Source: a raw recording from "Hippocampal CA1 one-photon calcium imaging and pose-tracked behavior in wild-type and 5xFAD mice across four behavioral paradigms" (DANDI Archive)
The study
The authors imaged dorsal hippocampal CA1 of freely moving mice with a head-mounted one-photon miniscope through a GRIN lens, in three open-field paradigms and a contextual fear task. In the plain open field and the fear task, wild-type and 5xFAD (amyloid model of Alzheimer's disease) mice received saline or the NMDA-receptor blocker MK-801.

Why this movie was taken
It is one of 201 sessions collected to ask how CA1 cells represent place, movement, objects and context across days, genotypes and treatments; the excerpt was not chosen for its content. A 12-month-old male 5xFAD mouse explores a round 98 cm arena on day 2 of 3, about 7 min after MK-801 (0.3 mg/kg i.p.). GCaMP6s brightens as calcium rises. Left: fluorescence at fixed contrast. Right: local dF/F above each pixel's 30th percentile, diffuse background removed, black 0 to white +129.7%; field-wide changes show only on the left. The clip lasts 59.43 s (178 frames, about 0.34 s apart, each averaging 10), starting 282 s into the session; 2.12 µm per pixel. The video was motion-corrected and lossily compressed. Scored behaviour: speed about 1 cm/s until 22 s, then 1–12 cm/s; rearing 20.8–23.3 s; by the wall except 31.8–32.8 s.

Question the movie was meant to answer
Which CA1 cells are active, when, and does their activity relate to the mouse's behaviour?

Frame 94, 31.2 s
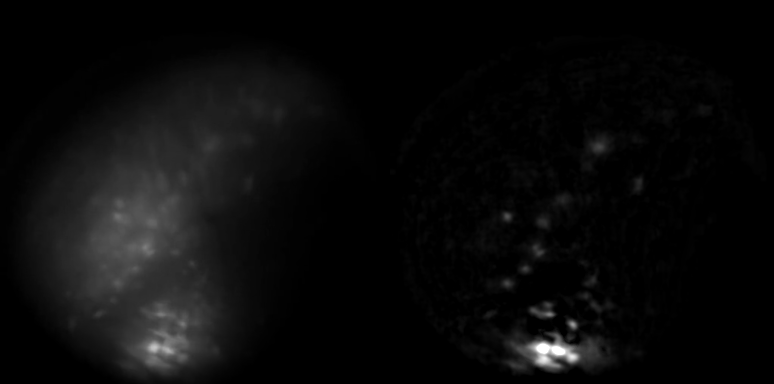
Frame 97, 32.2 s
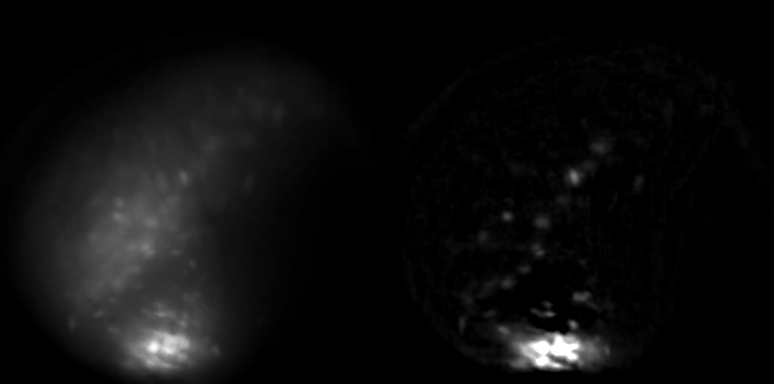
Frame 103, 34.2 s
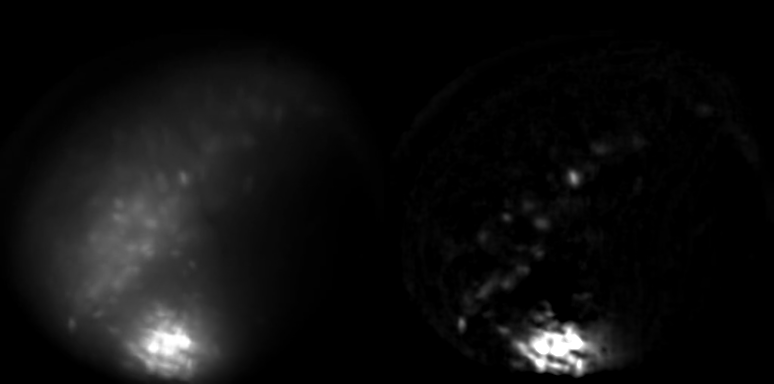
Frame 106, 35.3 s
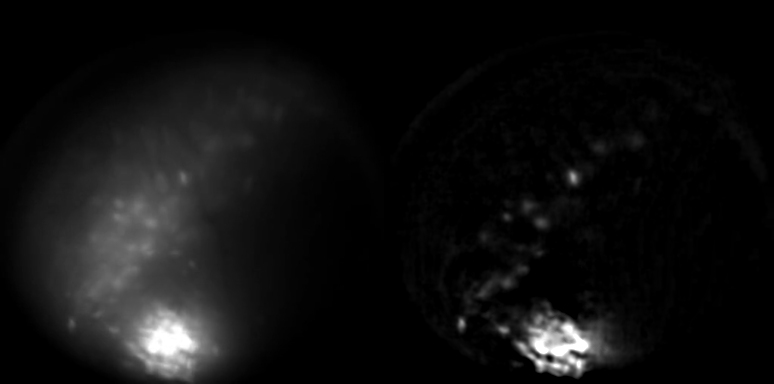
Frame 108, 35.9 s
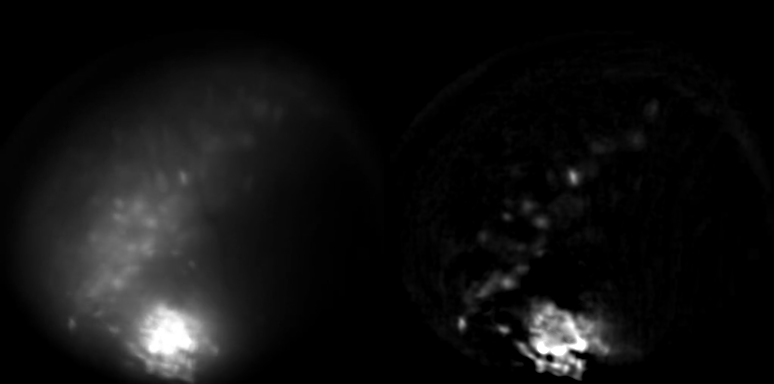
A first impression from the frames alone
A slow, confined calcium wave grows from a few cells in an awake, moving mouse. Seen: from about 29.5 s a pair of lower-edge cells climbs to the display ceiling. Adjoining tissue fills contiguously, and the outer boundary stops near 39 s after covering a patch roughly 200 µm wide (earlier note). Compact cells farther away switch on and off throughout, so the event is local. Raw fluorescence expands with it and reference cells hold still. Known (cited in the notes): the speed of about 18 µm/s fits calcium microwaves reported after viral indicator expression in CA1 and is slower than hippocampal spreading depolarization in slices. Inference: an indicator-related microwave leads. Its appearance with a CAG construct in a 5xFAD mouse would extend the reported conditions, and it would contaminate place or drug analyses. A focal seizure-like event is not excluded.

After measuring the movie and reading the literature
Slow calcium wave crosses a hippocampal patch
While a mouse walked about, a patch of its hippocampus roughly 200 micrometres wide lit up in sequence over about six seconds and then faded; similar events in the same mouse on an undrugged day and in one other mouse resemble a known side effect of virus-delivered calcium sensors, but the cause was not tested.

First, what is missing: the cause needs field potentials, a virus-dose or time-since-injection comparison and a count over all 201 sessions. None can be done here, and one test that could be run, post-event activity, went partly against the favoured reading.

What is seen: a few CA1 cells near the lower lens edge brighten from about 30 s and neighbouring tissue joins in sequence, until a patch about 200 µm across is lit. Time to half of each pixel's own maximum runs from 31.3 to 37.2 s and rises with distance from the seed (r=0.87). Four fixed thresholds give 17-20 µm/s. A simulated stationary source with scatter and clipping gives no delay, and never-clipped pixels keep it. Static cells shift about 1 px at most and far tissue stays equally sharp during the event. Projection is not involved. Ten-frame averaging blurs onset by a third of a second, far less than six seconds, but would hide fast rhythm. The excerpt was not chosen for content; one minute gives no rate.

Similar patches occur in 3 of 6 movies and 2 of 5 mice: the same mouse the day before without injection, overlapping the same cluster, and a second 5xFAD mouse given MK-801. MK-801 is thus not required in mouse F01. The replicates are less clean, being edge-cut or saturated, with lower far sharpness.

Interpretation: size, speed and plateau of the main event are near the published CA1 microwaves after viral indicator expression, 200-300 µm and 5-25 µm/s, at similar titres. Against this, the other two events fit faster (30-39 and 24-51 µm/s), growth goes both ways from the seed, and rises at 26 compact core sites fall from 1.6-2.1 to 0.5-0.9 per site per minute while far sites do not fall. Published microwaves lack post-wave depression and concentric expansion. Only three rises were counted afterwards and decay masks some, so this is suggestive. I put a microwave at 60%, focal seizure-like discharge at 25% and a small spreading depolarization at 10%. The mouse kept walking, and at least one core site rose again by 50 s; kainate-evoked waves in CA1 are far faster and cross the field.

The nearest paper, PMC11265795, already reports microwaves in an amyloid model. What may be new is the CAG promoter, the freely moving one-photon setting and occurrence minutes after MK-801. The record does not mention such events and no source paper was found. Whatever their cause, such events could affect place, drug or genotype analyses unless screened; that effect was not measured.

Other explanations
Focal seizure-like discharge (amyloid or indicator overload), about 25%: for, 5xFAD, plateau recruitment from a few cells, fewer rises afterwards; against, no arrest, confinement, no flashing at about 3 frames/s. Ten-frame averaging hides faster rhythm and there is no LFP.
Small spreading depolarization, about 10%: for, growth both ways from the seed and post-event reduction; against, it stops after about 200 µm, decays in seconds, and at least one compact core site rises again (38 to 70 units at 49.4-50.4 s). Kainate-evoked CA1 waves cross the field at about 1 cm/min, roughly 167 µm/s.
Normal place or movement activity, about 2%: three other mice walking in the same arena show no such patch.
MK-801 as necessary cause: contradicted by 1 of 3 events being in an uninjected session (same mouse). An effect on rate is untested.
Artefact, about 3%: motion, clipping and scatter rejected; focus unchanged in the main movie. In the two replicate movies far sharpness fell (0.0435 to 0.0331; 0.0681 to 0.0555), which brighter haze or a focus change would both give, so they are less clean.

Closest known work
Nearest: PMC11265795 (opened by passages): confined CA1 microwaves 200-300 µm, 5-25 µm/s, after synapsin AAV GCaMP/R-CaMP, also in an amyloid model (APPswe/PS1dE9, 3/6 mice). Same: region, approximate size and speed of the main event, plateau, titre. Differs: synapsin promoter and two-photon there; CAG, one-photon GRIN miniscope, freely moving 5xFAD here. Its authors say other promoters are not excluded. Left as new: the CAG/miniscope setting, and an event minutes after MK-801.
PMC4770289 (passages): freely moving CA1 miniscope, kainate wave across the whole field at about 1 cm/min.
PMC8775446 (passages): AAV-DJ-CAG-GCaMP6s in mouse CA1; no passage matched wave, aberrant or seizure.
PMC11592077 (passages): MK-801 open-field CA1 miniscope, AAV-syn-jGCaMP7s; raised cell-cell correlation, no waves in passages read.
PMC12405281 (passages): 5xFAD CA1 miniscope plus LFP, Syn-GCaMP6f; none in passages read.
PMC10998915, PMC5604087 (abstracts only): GCaMP-related seizures in dentate gyrus; epileptiform cortical events.

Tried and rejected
Growth from clipping or scatter: simulated stationary source gave no onset spread; data spread about 6 s. Drift: at most about 1 px. Plane fits over the halo gave 30-50 µm/s in the main movie and up to about 100 in F01 day 1; replaced by core-only seed-distance fits. My first speed claim (nearer 19-21 than 18 µm/s) is withdrawn: 17-20. My first wording that core neurons resumed firing is narrowed to 3 rises at 26 sites. F06 core had no countable rises before or after (12 sites), so it cannot test suppression; F01 day 1 was still decaying (0.5-1.6 before, 1.6 then 0 after) and is inconclusive. Right-panel shape not used. No genotype or rate claim: one wild-type clip.

